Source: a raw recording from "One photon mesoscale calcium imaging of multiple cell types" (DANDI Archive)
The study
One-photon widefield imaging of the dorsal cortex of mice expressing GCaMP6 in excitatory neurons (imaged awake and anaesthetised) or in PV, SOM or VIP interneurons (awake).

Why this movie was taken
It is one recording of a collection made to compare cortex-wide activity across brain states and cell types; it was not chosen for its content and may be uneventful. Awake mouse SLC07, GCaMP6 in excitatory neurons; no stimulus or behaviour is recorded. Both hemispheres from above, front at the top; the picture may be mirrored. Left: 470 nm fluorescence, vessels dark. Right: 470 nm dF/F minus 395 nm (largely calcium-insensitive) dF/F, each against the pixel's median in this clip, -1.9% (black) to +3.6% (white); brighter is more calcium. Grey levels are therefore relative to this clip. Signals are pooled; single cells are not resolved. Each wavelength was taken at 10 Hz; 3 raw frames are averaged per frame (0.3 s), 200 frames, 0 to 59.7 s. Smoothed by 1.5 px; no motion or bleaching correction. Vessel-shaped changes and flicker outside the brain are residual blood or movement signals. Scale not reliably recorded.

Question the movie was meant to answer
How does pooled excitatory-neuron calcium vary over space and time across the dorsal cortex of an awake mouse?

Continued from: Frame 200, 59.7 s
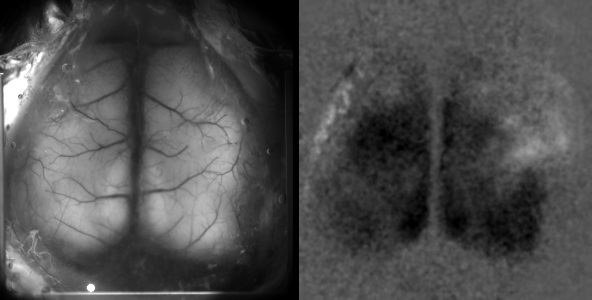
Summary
Excitatory neurons across the dorsal cortex work as linked areas, coupled by local, callosal and thalamic connections and restrained by interneurons. GCaMP6 reports their pooled calcium, lagging behind firing. With no stimulus recorded, activity never settled; areas rose and fell in turn, mostly in matched pairs, often within 0.3 to 1 s. Probable visual cortex burst at 9.0 s, then posterior cortex collapsed at 10.5 and 12.3 s. Posterior cortex was suppressed again from 21.3 s, then joined a widespread rise at 24.6 s. The midline collapsed at 28.8, 29.7 and 33.0 s. Limb and trunk somatosensory cortex fired at 38.4 s, visual cortex by 39.6 s and anterolateral cortex by 40.2 s. Motor and orofacial cortex burst at 50.1 s and most strongly at 52.8 s, and was low by 54.0 s. Nearly global down-swings came at 33.6, 36.0 and 56.4 to 56.7 s. A bilateral somatosensory burst at 58.2 to 58.5 s ended in wide suppression at 59.7 s. Recruited inhibition or withdrawn thalamic drive could explain the rapid falls; neither was measured. Blood signals followed strong bursts by roughly a second and make some later troughs and lingering activity uncertain.

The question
The movie answers this partly. Pooled excitatory calcium varies as a changing mosaic of areas rather than one uniform rise and fall or a single travelling wave: the cortex-wide average carries about 40% of the variance here, against about 75% in the anaesthetised recording of the same mouse. Matching areas of the two hemispheres are strongly correlated (r about 0.8 to 0.95, highest in retrosplenial cortex), as in other awake mice, where bilateral matching is best near the midline (PMC6510533). Amplitude and timing still differ between sides: only one lateral patch remains active at 59.7 s. No fixed opposition is found: retrosplenial and anterolateral cortex, and limb and orofacial cortex, are only weakly and positively correlated, despite moments of opposite state (51.9 s, 58.2 s). Changes range from 0.3 s switches to suppression lasting seconds. Area names are inferred from position and values are relative to this clip. The brain itself did not shift, but streaks such as that at 17.1 s show incomplete blood or movement correction. Without behaviour, causes and arousal state remain unknown.

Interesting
1. Probable retrosplenial cortex repeatedly fell by 2 to 3% on both sides within 0.3 s (18.0 to 18.3 s, 45.0 to 45.3 s, 55.8 to 56.1 s) while the reference hardly fell, so blood is an unlikely cause. I am confident of the falls, not their cause. Record thalamic and interneuron activity with faster imaging, and body and pupil video.

2. One visual area led its partner by nearly a second (38.7 to 39.6 s), far longer than callosal conduction. The same side also led at 24.0 s, while its partner seemed to lead at 27.3 s; across the clip the two correlate best without lag. Separate thalamic drive or slow recruitment could explain these events. Test with faster imaging, eye tracking and callosal silencing.

3. Visual cortex in one hemisphere sometimes formed an active ring around a quieter centre (42.6, 43.8 and 49.5 s), possibly higher visual areas active without part of primary visual cortex. The monocular part of primary visual cortex is less bilateral than other areas in other mice (PMC6510533). At 43.8 and 49.5 s the ring is clear in the fluorescence itself, so blood is an unlikely cause, but the areas were not mapped. Retinotopic mapping in the same mouse would test this.

